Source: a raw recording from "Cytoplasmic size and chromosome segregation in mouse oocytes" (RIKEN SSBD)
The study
The authors make the cytoplasm of mouse oocytes smaller (halved) or larger (doubled), film them with controls through meiosis I, and ask how cytoplasmic size bears on the spindle, on the chromosomes and on entry into anaphase.

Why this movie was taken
It is one of many recordings of single live oocytes collected to compare cytoplasmic sizes. Whether this oocyte is halved, doubled or control was not recorded, nor was its stage at the first frame. It was not chosen for what it shows and may be uneventful. Left panel: confocal fluorescence, a maximum projection of 11 planes 4 µm apart, so depth is lost. Green (EGFP channel) is probably spindle microtubules and magenta (mCherry channel) probably chromosomes; both are inferred, as the archive names no markers. Right panel: transmitted light, middle plane only. Each panel is 53 µm wide (0.119 µm per pixel), so the field may not hold the whole cell. 162 frames, about 5.17 min apart, 0 to 832 min; 32 are missing and black. Contrast is fixed per channel for this movie, so a weak channel can be mostly background; images are smoothed and bleaching is uncorrected. Jumps of the whole field are probably re-centring by the microscope.

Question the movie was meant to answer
How do the spindle and chromosomes behave over time in an oocyte, and does this depend on cytoplasmic size?

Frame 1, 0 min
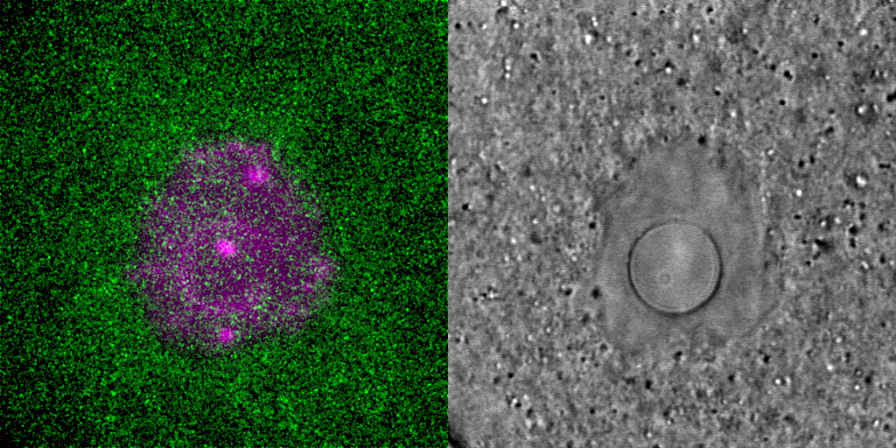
This mouse oocyte is still in prophase I arrest, its nucleus (the germinal vesicle) intact. In transmitted light the nucleus is a smooth, organelle-free area about 22–27 µm across within granular cytoplasm, holding one round nucleolus about 10.5 µm wide. The probable chromosome marker fills the nucleus, as expected if unbound marker mixes with diffuse chromatin; a thin ring of it follows the nucleolus, and three bright foci stand out, probably clustered pericentromeric heterochromatin, with a fainter fourth at the nuclear edge. One overlies the nucleolus and may sit on its surface, though the projection cannot show this. The probable microtubule marker is weaker over the nucleus and about 30% stronger just outside it than in distant cytoplasm, with no spindle or clear asters, so the envelope still seems to separate the two compartments. The slightly uneven nuclear outline could precede breakdown, but one frame cannot tell.

Normally, Cdk1 activation dissolves the envelope and condenses the paired homologous chromosomes. Lacking centrioles, the oocyte builds its spindle from many microtubule-organizing centres, aligns the bivalents over hours, moves the spindle to the cortex and expels a polar body. The spindle checkpoint delays anaphase until kinetochores attach. The experiment asks whether cytoplasmic volume alters spindle assembly and dilutes that checkpoint signal. The cell's edges lie mostly outside the field, so its size class cannot be judged from this frame.

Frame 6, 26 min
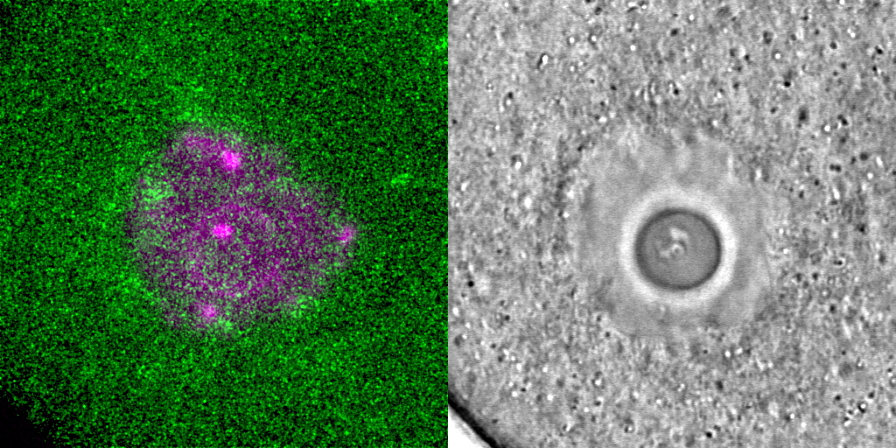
The oocyte remains in prophase arrest, but compact patches of the probable microtubule marker now lie along the nuclear rim, with a separate cytoplasmic spot; such patches were faint or absent in the first 10 min. The broader zone of marker around the nucleus was there at 0 min and has not strengthened, so local gathering, not a new perinuclear zone, is the change. The patches are probably microtubule-organizing centres and short microtubules; in other mouse oocytes such centres are stretched and fragmented along the envelope before breakdown (PMC4501430). The whole cytoplasm is also about 1.4 times brighter, but transmitted light brightened by as much, so that general rise is optical.

The envelope still holds: the chromosome marker stays confined to the nucleus, and the nucleolus persists. Its slightly smaller, darker look varies with focus and does not show dissolution. The nuclear outline keeps changing between rounded and angular, perhaps because cytoskeletal forces push on a flexible envelope, so its unevenness at 0 min was weak evidence of imminent breakdown. The fourth chromatin focus is now clear at the nuclear edge.

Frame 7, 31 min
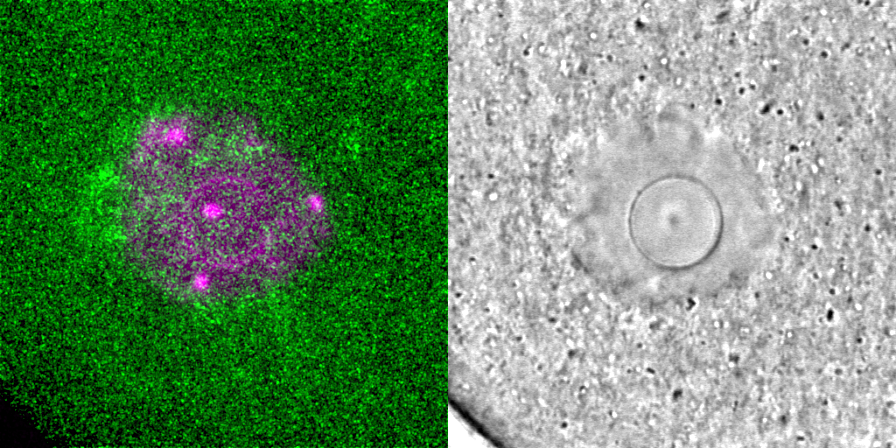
The oocyte is still arrested with an intact envelope, but microtubule assembly at the nucleus is becoming one-sided. The probable microtubule marker forms a broader patch just outside the envelope there, modestly stronger relative to distant cytoplasm than at 26 min; the brightening of the whole field again matches transmitted light and is optical. Weaker patches overlie the nucleus. These could lie above or below it in the projection, so they do not show entry, and the chromosome marker remains confined.

The nucleus is deforming as well as shifting: its outline has become scalloped and its pointed corner has rounded off. One peripheral chromatin focus has moved about 6 µm relative to the nucleolus, the others less, so this is not simple drift. Microtubules or actin probably push and pull the envelope and the chromatin attached to it.

The thin chromatin ring around the nucleolus is clearer than at 26 min. With much chromatin still diffuse and three large foci away from the nucleolus, this suggests an intermediate configuration: a ring with dispersed chromatin and chromocentres means the compact, maturation-competent arrangement is incomplete (PMC10380668). The nucleolus keeps its size; its paler look is probably a focus change.

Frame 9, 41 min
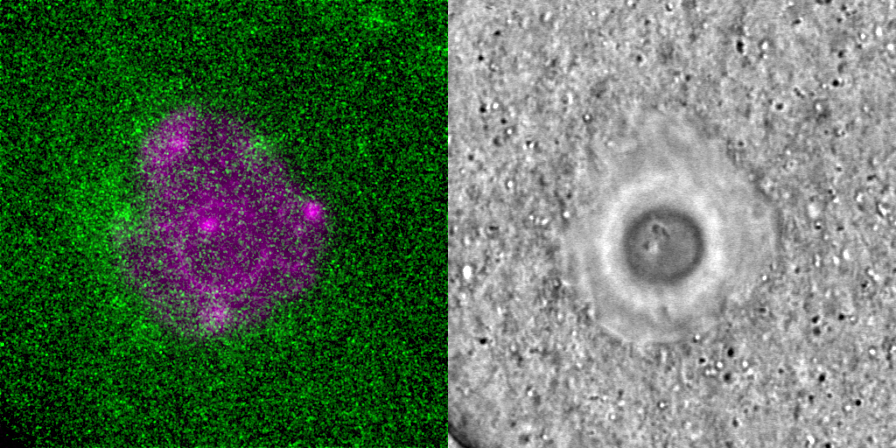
The oocyte is still in prophase arrest, and its one-sided microtubule build-up at the nucleus has grown. The strong patch of probable microtubule marker looks dimmer than at 31 min only because the whole field darkened, transmitted light included; relative to the surrounding cytoplasm it now covers about 80 µm² outside the envelope, against about 30 µm² then, and small patches also sit at other points on the rim. Organizing centres have probably gathered or spread along this flank and nucleate more microtubules, although a focus shift could contribute. Little signal overlies the nucleus now.

The nucleus is still being reshaped. It has lengthened to about 27 µm along one axis, and the patch lies against a shallow indentation of the envelope, while the chromatin foci nearest its two ends have separated by about 3 µm. Microtubules could be pressing the pliable envelope inward there, or merely filling the dent; the frames cannot separate these, nor show whether actin acts.

The chromosome marker remains sharply confined, so the envelope still holds. The nucleolus looks smaller and dark with a bright halo, mostly from defocus, not dissolution; the small inclusions within it may be nucleolar vacuoles.

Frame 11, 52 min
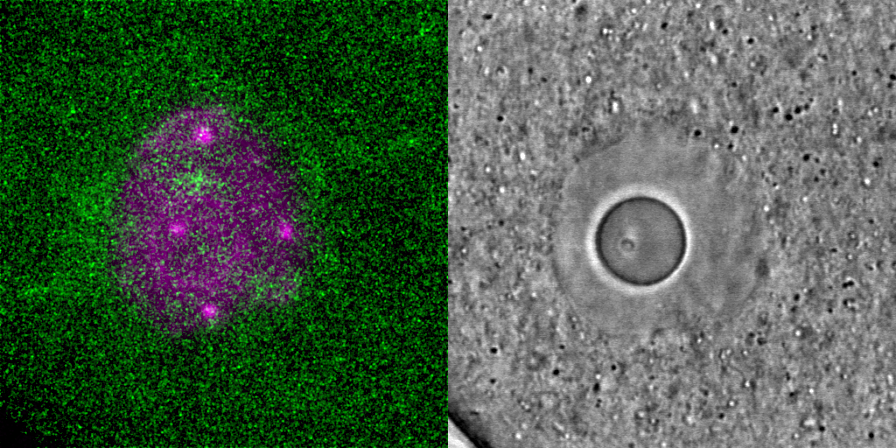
The oocyte is still arrested in prophase I, with the chromosome marker confined by an intact envelope, while microtubule signal persists at its nucleus. The flank patch of probable microtubule marker has shrunk to roughly half its 41-min extent but remains, and a compact patch overlying the nucleus, about 12 µm² in area, is now the brightest relative to the cytoplasm so far. It leaves the chromosome signal beneath it undiminished, so it probably lies above or below the nucleus; a smaller patch near the nuclear edge coincides with a roughly 20% weaker chromosome signal and may press into the envelope. Both are probably microtubule-organizing centres, moving or spreading over the nuclear surface. There is no spindle assembly.

The nucleolus is sharply focused and about 10.6 µm wide, close to its starting size, confirming that its smaller look at 41 min was defocus. The indentation facing the microtubule-rich flank has smoothed out, leaving an egg-shaped nucleus still about 27 µm long, so the dent was temporary and the envelope stays pliable. The nucleolus moved roughly 2.6 µm, while the chromatin foci shifted by different amounts and in different directions; neither drift nor rigid rotation alone explains this. Cytoskeletal forces probably move envelope-attached chromatin, although nuclear tilting could contribute in projection.

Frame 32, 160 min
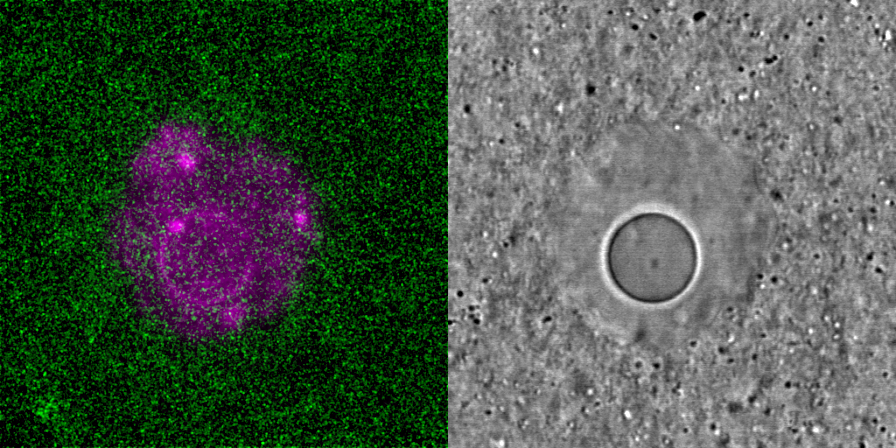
The oocyte is still in prophase arrest at 160 min, with the chromosome marker confined and the nucleolus a sharp 10.5 µm sphere. The early perinuclear microtubule build-up did not lead to breakdown. Its compact patches had largely gone by 57–67 min, leaving a diffuse zone around the nucleus still about 20–25% above distant cytoplasm; one cytoplasmic spot well away from the nucleus may be an organizing centre. Three other oocytes filmed in this study broke down within about 85 min, one of them the same day, so this cell is exceptional: inhibited, slow to raise Cdk1 activity, or not yet competent.

The nucleus has formed a lobe holding one chromatin focus. It began as a corner at 72 min and is still present at 160 min, so it outlasts the earlier dents; uneven cytoskeletal force or local envelope weakness could explain it. The chromatin ring has gained slightly on the nucleoplasm, from about 1.45 to 1.55 times, perhaps because chromatin is slowly gathering there. The nucleolus has shifted within the nucleus, and the focus that overlay it now lies at its rim, supporting attachment to its surface.

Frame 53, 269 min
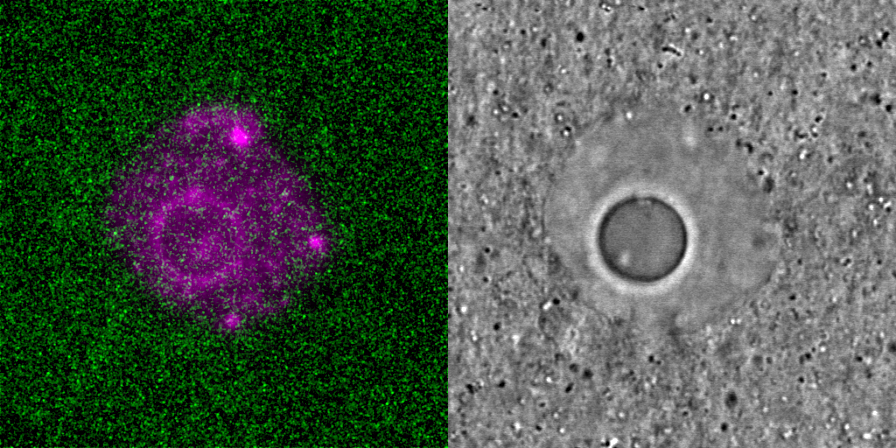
The oocyte is still in prophase arrest at 269 min, with the chromosome marker confined to the nucleus and the nucleolus still a sharp sphere about 10.5 µm wide. The diffuse zone of probable microtubule marker around the nucleus has faded further, from about 25% above distant cytoplasm at 160 min to under 10%, without asters at the envelope, so perinuclear microtubule organization is declining. The cytoplasmic spot seen at 160 min is no longer visible; it may have dispersed or left the imaged volume. More than four hours without breakdown makes sustained arrest, through inhibition, incompetence or failure to activate Cdk1, more likely than a short delay.

The chromatin is changing slowly: the ring around the nucleolus now stands about 1.65 times above the nucleoplasm, and the nucleoplasm looks grainier. In other oocytes chromatin condenses around the nucleolus over many hours in culture (PMC9527251).

The envelope remains pliable. The lobe was still distinct at 248 min, but has since broadened into the main outline. The three peripheral chromatin foci now sit at corners of the nucleus, consistent with cytoskeletal forces acting where heterochromatin is anchored, though cause and effect cannot be separated. The nucleolar focus overlay the nucleolus at 248 min, then returned to its rim, dimmer, which fits chromatin moving with, or over, the nucleolar surface.

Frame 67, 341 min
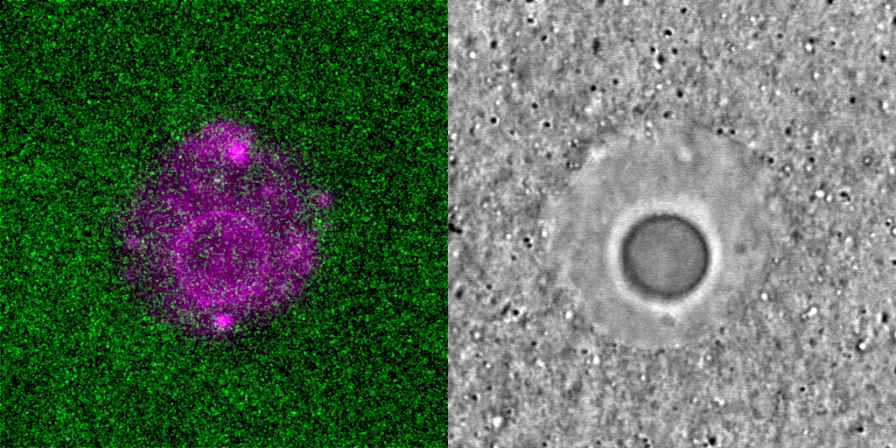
The oocyte remains in prophase arrest at 341 min: the envelope still confines the chromosome marker, and the nucleolus persists at about 10 µm. The probable microtubule marker stays diffuse with no asters or spindle, so these 72 minutes bring no visible progress toward breakdown.

Chromatin on the nucleolus is still moving. The nucleolar focus shifted about 3.4 µm from the rim to overlie the nucleolus between 279 and 295 min, returned toward the rim by 315 min, and faded from 331 min. The chromatin ring stayed coherent throughout, so rocking or rotation of the nucleolus with its attached chromatin is likely. The fading does not show decondensation: both this focus and a peripheral one have dimmed and recovered before, as expected if they move between widely spaced planes.

The lobe noted earlier had not been lost for good: the envelope bulged past the same focus at 315 min, flattened by 331 min and is rounded now. Cytoskeletal forces, perhaps actin-driven since no microtubule structure is evident there, probably keep agitating the pliable nucleus.

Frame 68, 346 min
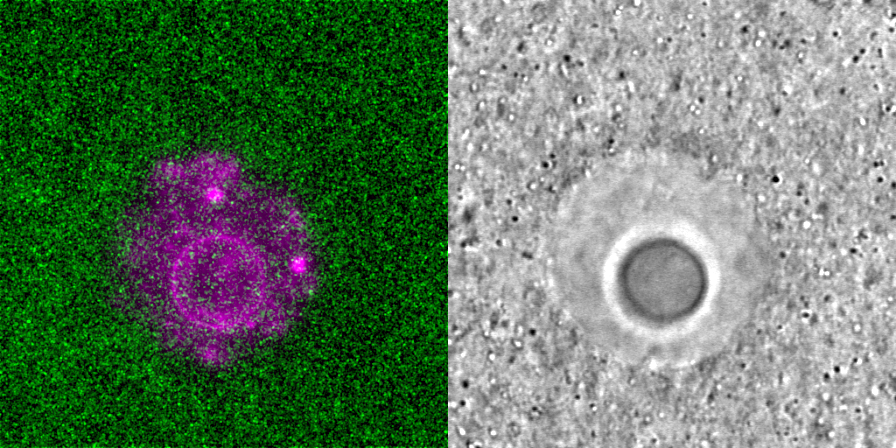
The oocyte is still in prophase arrest, but its nucleus and attached chromatin have rearranged markedly within five minutes. The peripheral focus that sat near the nuclear edge has moved about 3 µm relative to the nucleolus and is now about 2 µm closer to it, while the chromosome marker spreads past it into a broad, notched lobe. The mid-plane outline is smoother, so the lobe probably lies partly above or below it. The nucleolus and nucleus shifted together by about 3 µm, perhaps mostly re-centring, but the focus moved relative to both.

A second peripheral focus has brightened sharply while the one on the nucleolus's far side has dimmed. This opposite change fits tilting or rolling of the nucleus, which would carry foci between the widely spaced planes; it does not indicate condensation. Cytoskeletal agitation remains the likely driver.

The nucleolus is unchanged at about 10.5 µm, with its chromatin ring intact. The chromosome marker is still largely confined, and no asters have appeared, so breakdown is not evident. The cytoplasm's general brightening tracks transmitted light and is optical.

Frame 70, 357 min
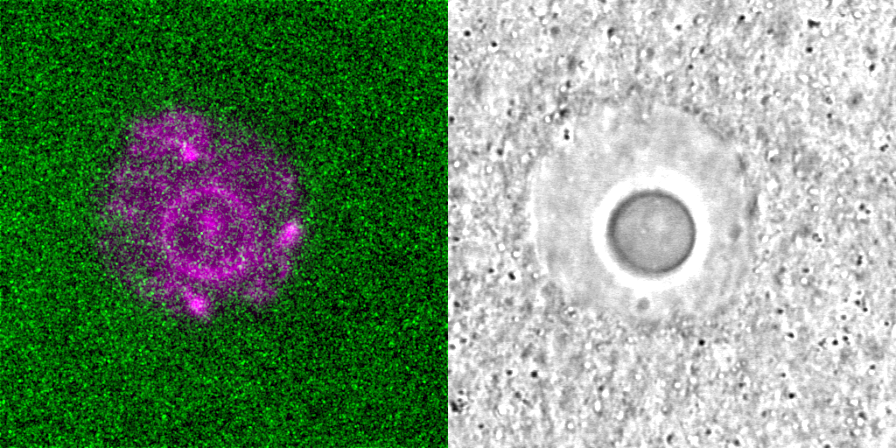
The oocyte remains in prophase arrest at 357 min: the envelope still confines the chromosome marker, the nucleolus stays about 10.5 µm wide, and the probable microtubule marker shows no asters.

Chromatin attached to the nucleus keeps changing depth. The focus on the far side of the nucleolus, dim at 346 min, has brightened again, and a small dark body now lies at the same place in the mid-plane transmitted-light image. It is probably compact heterochromatin that has moved into that plane, supporting the tilting explanation over any loss or gain of chromatin. The nucleolar focus has also reappeared, now broad and overlying the nucleolus, so its earlier fading was not dissolution.

Relative to the nucleolus, two peripheral foci moved about 2 µm in opposite rotational senses while the far-side one barely moved, so local deformation probably accompanies tilting. Nucleus and nucleolus shifted together by about 6 µm, mostly by 351 min, which may be re-centring.

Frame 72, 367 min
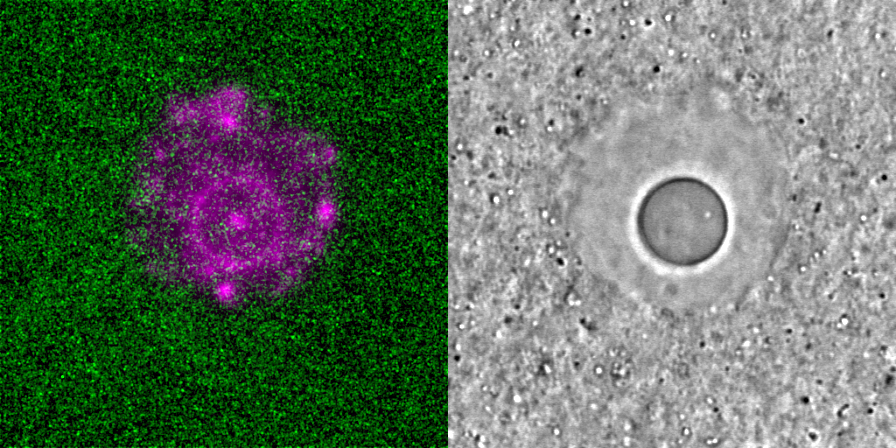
The oocyte is still in prophase arrest at 367 min. The envelope confines most of the chromosome marker, the nucleolus remains about 10.5 µm wide, and the probable microtubule marker is diffuse with no asters.

The nucleus is still moving in depth. At 362 min the nucleolar focus and two of the three main peripheral foci faded together, while the focus in the notched lobe stayed bright. By 367 min all four were bright and compact. The small dark body beyond the nucleolus in transmitted light also disappeared and returned with its matching focus, strengthening its identification as heterochromatin passing through the mid-plane. This reversal within ten minutes rules against lasting condensation; axial movement or refocusing explains it better.

The envelope also deforms: the lobe's focus moved about 2.4 µm farther from the nucleolus after 362 min, while the focus on the opposite side kept its distance. Cytoskeletal agitation probably continues. The shared 5–6 µm shift of nucleus and nucleolus after 362 min may be re-centring.

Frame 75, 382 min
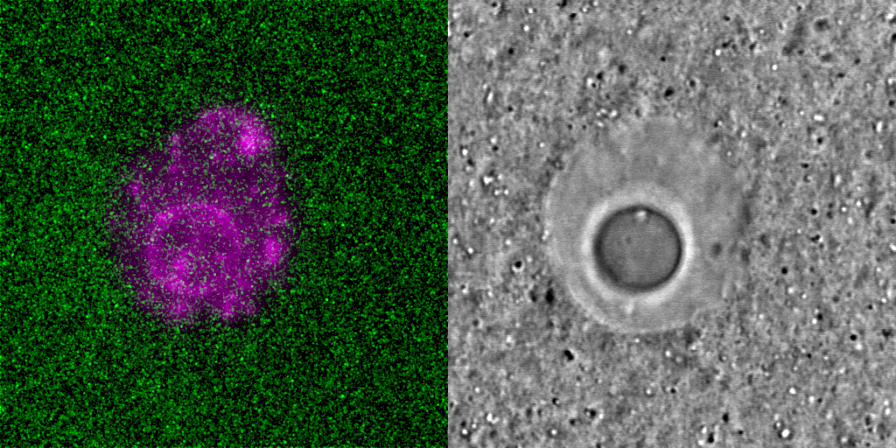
The oocyte is still in prophase arrest at 382 min, but its nucleus has turned and been reshaped further. The lobe's chromatin focus swung about 8 µm relative to the nucleolus, mostly by 377 min, while the other two main peripheral foci moved only about 1–1.5 µm. A rigid in-plane rotation would not do this, so local envelope deformation probably accompanies tilting. By 382 min the lobe projects more distinctly and the opposite end is notched, though the mid-plane outline is smoother.

The nucleolus is probably rotating too: a small inclusion, if it is the same one, moved from one side to the rim, and the nucleolar focus vanished at 377 min, then returned broad and off-centre.

The small dark body seen at 367 min is gone, and another lies at a different peripheral focus. This extends its identification as heterochromatin entering the mid-plane. The chromosome marker stays confined and no asters have formed, so cytoskeletal agitation, not breakdown, remains the likelier explanation.

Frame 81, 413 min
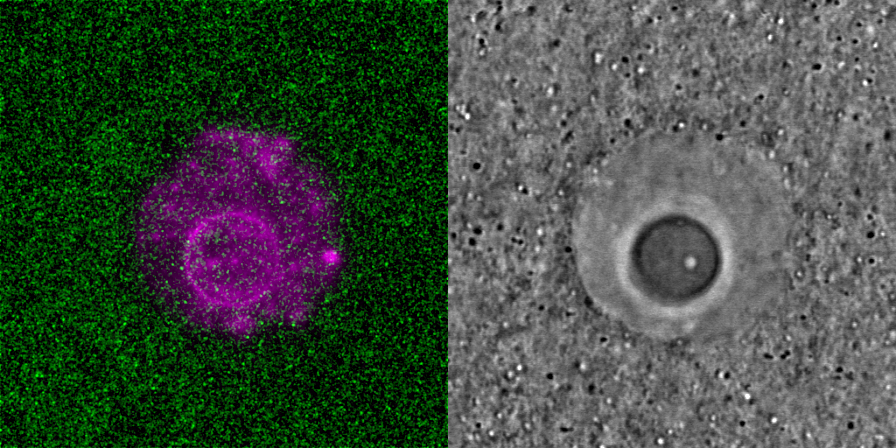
The oocyte is still in prophase arrest at 413 min, but its envelope pushed out a narrow-necked lobe and largely lost it again. The lobe was broad at 398 min. By 403–408 min it projected as a bud roughly 8 µm wide carrying the brightest chromatin focus, and within the next five minutes the nucleus was nearly round, about 25 µm across. So fast a reversal fits a pliable envelope recoiling after a transient push or pull, probably cytoskeletal, although tilting could hide part of the lobe in projection. The chromosome marker stays confined, so there is no sign of lasting rupture.

The lobe's focus dimmed as the lobe receded, probably by leaving the sampled planes. Another focus moved about 2.5 µm farther from the nucleolus and stays bright at the nuclear edge.

The nucleolus, still about 10.5 µm wide, keeps turning: an inclusion travelled about 2.5 µm across it from 403 to 413 min, while the chromatin ring stayed intact. The probable microtubule marker shows no asters, so this agitation is not progress toward breakdown.

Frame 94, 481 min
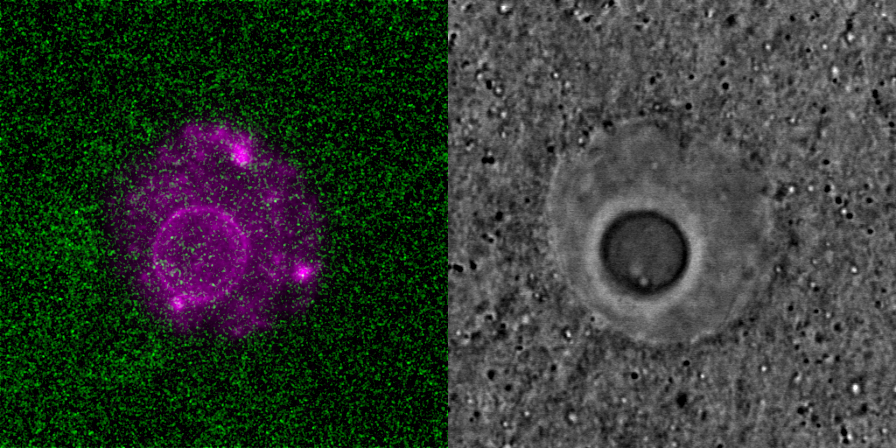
The oocyte is still in prophase arrest at 481 min, but its nuclear lobe formed again and then receded more gradually. By 424 min the lobe's chromatin focus lay about 16.6 µm from the nucleolus centre, up from roughly 13 µm at 413 min. It was still extended at 460 min, then returned to about 13 µm as the nucleus rounded to about 26 µm across. The lobe was much less distinct in the mid-plane at 424–434 min, so it lay partly at another depth; the fast loss at 413 min may therefore have been largely tilting, not recoil as I favoured.

The focus opposite the lobe, faint at 413 min, sharpened by 424 min and now sits at the nucleolar rim, while the third stayed about 11–13 µm from the nucleolus. This uneven movement suggests local cytoskeletal deformation combined with turning. Nucleolar inclusions also changed position, but the nucleolus remains about 10.5 µm wide with its chromatin ring intact.

The chromosome marker stays confined. The probable microtubule marker is slightly stronger beside one side of the nucleus but diffuse, without asters, so eight hours of agitation still show no progress toward breakdown.

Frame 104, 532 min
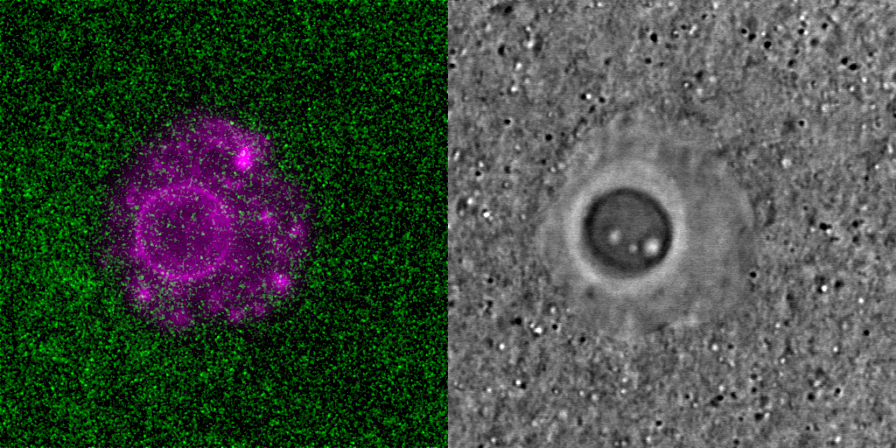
The oocyte is still in prophase arrest at 532 min, while its envelope keeps bulging and relaxing. A distinct lobe carried the brightest chromatin focus at 491–506 min, flattened by 517, stood out again at 522 and is broad now. At 491 min the mid-plane outline was nearly round, so that bulge lay mostly at another depth; at 522 the plane itself was notched, so real deformation contributes. At 522 the lobe extended well past its focus, which was then only about 9.5 µm from the nucleolus centre. Force on the envelope probably need not act through that heterochromatin, which weakens my 269-min suggestion.

The focus beside the nucleolar rim at 481 min moved from about 6.5 to 9 µm from the nucleolus centre by 506, so it was probably envelope-associated. More weak foci now dot the nucleoplasm than in the first hours, the end of a gradual coarsening since the start, while the ring stands about 1.7 times above the nucleoplasm against 1.45 at first. This fits slow, partial condensation and gathering of chromatin at the nucleolus, though continued marker loading could contribute; it is not the abrupt condensation of breakdown.

The nucleolus persists, and shifting inclusions suggest continued turning. The softer mid-plane outline is probably defocus, since the chromosome marker remains confined and no asters have formed.

